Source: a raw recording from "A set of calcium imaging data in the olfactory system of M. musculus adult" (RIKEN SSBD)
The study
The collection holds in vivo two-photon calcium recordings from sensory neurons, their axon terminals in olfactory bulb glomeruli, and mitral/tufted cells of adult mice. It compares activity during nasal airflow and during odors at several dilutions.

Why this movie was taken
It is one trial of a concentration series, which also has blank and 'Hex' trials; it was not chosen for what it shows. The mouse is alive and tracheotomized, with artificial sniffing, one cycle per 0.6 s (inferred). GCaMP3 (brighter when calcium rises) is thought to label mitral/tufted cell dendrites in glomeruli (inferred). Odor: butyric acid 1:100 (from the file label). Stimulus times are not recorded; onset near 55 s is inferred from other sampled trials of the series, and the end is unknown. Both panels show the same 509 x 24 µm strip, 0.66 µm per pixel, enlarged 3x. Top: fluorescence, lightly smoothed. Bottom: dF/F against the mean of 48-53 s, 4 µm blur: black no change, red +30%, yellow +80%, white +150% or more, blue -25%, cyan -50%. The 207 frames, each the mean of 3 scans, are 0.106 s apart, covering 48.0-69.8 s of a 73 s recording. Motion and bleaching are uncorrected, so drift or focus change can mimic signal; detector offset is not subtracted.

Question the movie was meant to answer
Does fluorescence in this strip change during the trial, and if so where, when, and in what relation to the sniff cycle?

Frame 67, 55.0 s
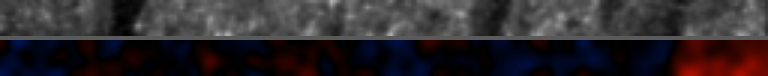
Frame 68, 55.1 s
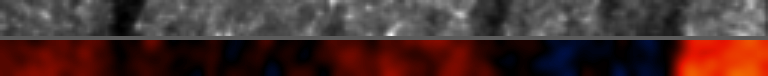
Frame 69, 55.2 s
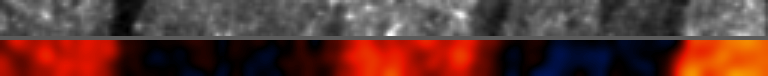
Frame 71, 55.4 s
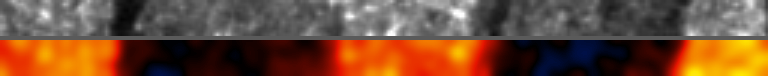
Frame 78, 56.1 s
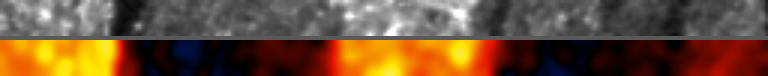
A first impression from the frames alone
The first glomerulus excited gives about one second of response, then stays low and loses its airflow pulse to the end of the movie. Seen: the far-end tufts rise first (55.0 s), reach about 65%, collapse from 55.6 s while the other two regions hold, cross below their mean near 56.6 s and stay 11-15% low without a 0.6 s pulse. This outlasts the probable odor end (about 61.5 s) by some 8 s. A no-odor trial of the strip lacks it. Established: in other mice, suppressed mitral/tufted calcium usually comes with reduced glutamate input (PMC8059884). Inference: the earliest-responding receptor type may be so strongly driven that its sensory neurons enter depolarization block or deep adaptation, which would remove both odor drive and airflow drive. The low level would then show how much resting calcium airflow normally supports. Presynaptic or dendritic inhibition is the main alternative. Persistence after odor could reflect retained butyric acid or slow recovery.

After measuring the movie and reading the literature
One sniff of strong odor silences a glomerulus
In one trial, a unit in a mouse's olfactory bulb answered strong butyric acid for about one sniff, then dropped below its resting level and stopped pulsing with airflow for the remaining 12 seconds filmed, while the neighboring unit kept pulsing.

The claim rests on one region in one trial; no repeat, weaker butyric acid trial or sensory-terminal recording was available, so the cause is untested.

Seen: before odor, every region in the strip brightens once per 0.6 s airflow cycle. At 55.0 s the far-end region responds, about one 0.1 s frame before two others. It peaks at 55.4-55.5 s, falls after 55.63 s with a time constant of 0.49 s, and by 57 s is below rest, while the other two stay bright. It then sits 22-30% below rest after gamma inversion, or about 11% with detector offset kept. Its pulse drops to 5%. A pulse is found in 28 of 28 patches before and 2 of 28 after, against 19 and 20 of 20 in the neighbor. Of 30 region-movies it is the only one below 0.2 of its resting pulse. Image shift, focus, frame averaging and display scaling do not explain it, because the neighbor about 10 um away went through the same processing.

The blank lacks it. In three Hex trials the same region shows sustained, sniff-locked excitation and then keeps 0.55-0.73 of its pulse. This is weak support: in Hex 1:100 two regions that were suppressed, never excited, lose as much, and a strongly excited one gains pulse. After butyric acid, two other excited regions end with 0.37-0.40 of their pulse although their level is at or above rest. So level and pulse are not tightly tied.

Inferred: sensory neurons of the most sensitive type fall silent after a first burst (about 0.65 for silence, about 0.4 for depolarization block itself). Conway et al. (PMC11633753) described this response shape in the most sensitive glomerulus, in dendrites and nerve terminals, concluded that bulbar circuits did not make it, and modeled block. They saw delayed rebounds; none occurs here by 69.8 s. Inhibition in the bulb is the main rival: it can erase a pulse without prior excitation, as two regions in Hex 1:100 show, though those regain about half within seconds. Retained odor may prolong the effect, since another region is still 49% up at 61.5-65 s.

What may be new is narrow: the airflow-locked pulse also disappears, for about 8 s past the inferred odor end. The probable source paper (Iwata et al. 2017, inferred) was not readable and may plot this. Repeats at several butyric acid dilutions, with terminals imaged and longer recordings, would settle it.

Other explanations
1. Bulbar inhibition of dendrites or terminals, about 0.25. For: in Hex 1:100, E and F lose their pulse during odor without prior excitation (peak-to-trough 22.5 to 3.7 and 14.1 to 2.9; no peak at the sniff frequency), and both stay partly low afterwards. So pulse loss does not identify block. Against: E and F regain about half their pulse within seconds of odor end, G none; G was strongly excited first; PMC8059884 finds suppressed mitral/tufted calcium nearly always with suppressed glutamate input.

2. Receptor desensitization without block: about 0.25, counted inside the 0.65 for sensory silence. It gives the same signal here.

3. Retained odor prolonging any of these: likely as a contributor, not an exclusive rival. L is still +49% at 61.5-65 s, while most Hex responses end within 1-3 s. If odor remains, 'after odor end' is not proven; odor end itself is inferred.

4. Motion, focus, bleaching or display processing: below 0.03. Neighbor F, about 10 um away, keeps its level and pulse.

5. Sniffing stopped or air path changed: below 0.03 as a cause of G's loss, because the five other regions keep pulsing. Against a fully clean record: pulse phase in L, B, E and F moves by about 0.3-0.5 cycle at odor onset while C does not. This is unexplained.

6. Dye failure or calcium overload in this glomerulus: below 0.05, not excluded.

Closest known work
PMC11633753, Conway et al. 2024, opened, nearest. Same: most sensitive glomerulus; strong odor turns a sustained response into a brief one that drops below baseline, in mitral/tufted dendrites and nerve terminals; delayed rebound long after the stimulus; depolarization block modeled. Different: ethyl tiglate and hexyl acetate, awake freely breathing mice; the passages I read (not the whole paper) do not report loss of an airflow-locked pulse. Left as new: only that pulse loss.

PMC8059884, Moran et al. 2021, opened. Same: higher concentration gives strongly adapting glutamate input; suppressed calcium goes with suppressed glutamate. Different: no lasting loss of airflow drive in the passages read.

PMC11908152, Subramanian et al. 2025 preprint, opened. Same: sensitive mitral/tufted glomeruli are non-monotonic with concentration. Different: explained by bulbar inhibition.

PMC4585128, opened. Same: odor responses stay reduced for minutes after a 30 s odor, attributed to the periphery. Different: resting pulse not the measure.

PMC13116878, opened. Same: basal glomerular calcium depends on spontaneous and airflow-driven sensory spiking. Different: no strong-odor silence.

Not available: PMC3761593. Seen only in Conway's reference list: Tadres 2022, PMC9757753.

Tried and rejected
- Motion, defocus, saturation, repeated frames: rejected.
- Phase slip making a fixed-frequency fit miss the pulse: rejected by per-cycle and any-frequency measures.
- Averaging: each frame is the mean of 3 scans at 0.106 s, about 5.7 frames per sniff, and the same processing shows the pulse in F, E and B. Gamma and an unknown offset change percentages but cannot remove a pulse from one region. The excerpt ends at 69.8 of 73 s, so later recovery is unseen.
- My earlier claim that the aftereffect is graded and that level and pulse shrink together: withdrawn; L, C, B, E and F speak against it.
- Pulse loss as a unique sign of block: rejected.
- File number as time order: unsafe. Registered position drifts from blank through Hex 1:8100, 1:2700, 1:100 to butyric acid 1:100 (dx 0, 0, -2, -4, -9 px), so the trial lies at one end of the series and trials 18-22 do not prove recovery.
- The first shift measurement failed on a software argument, redone in a check.

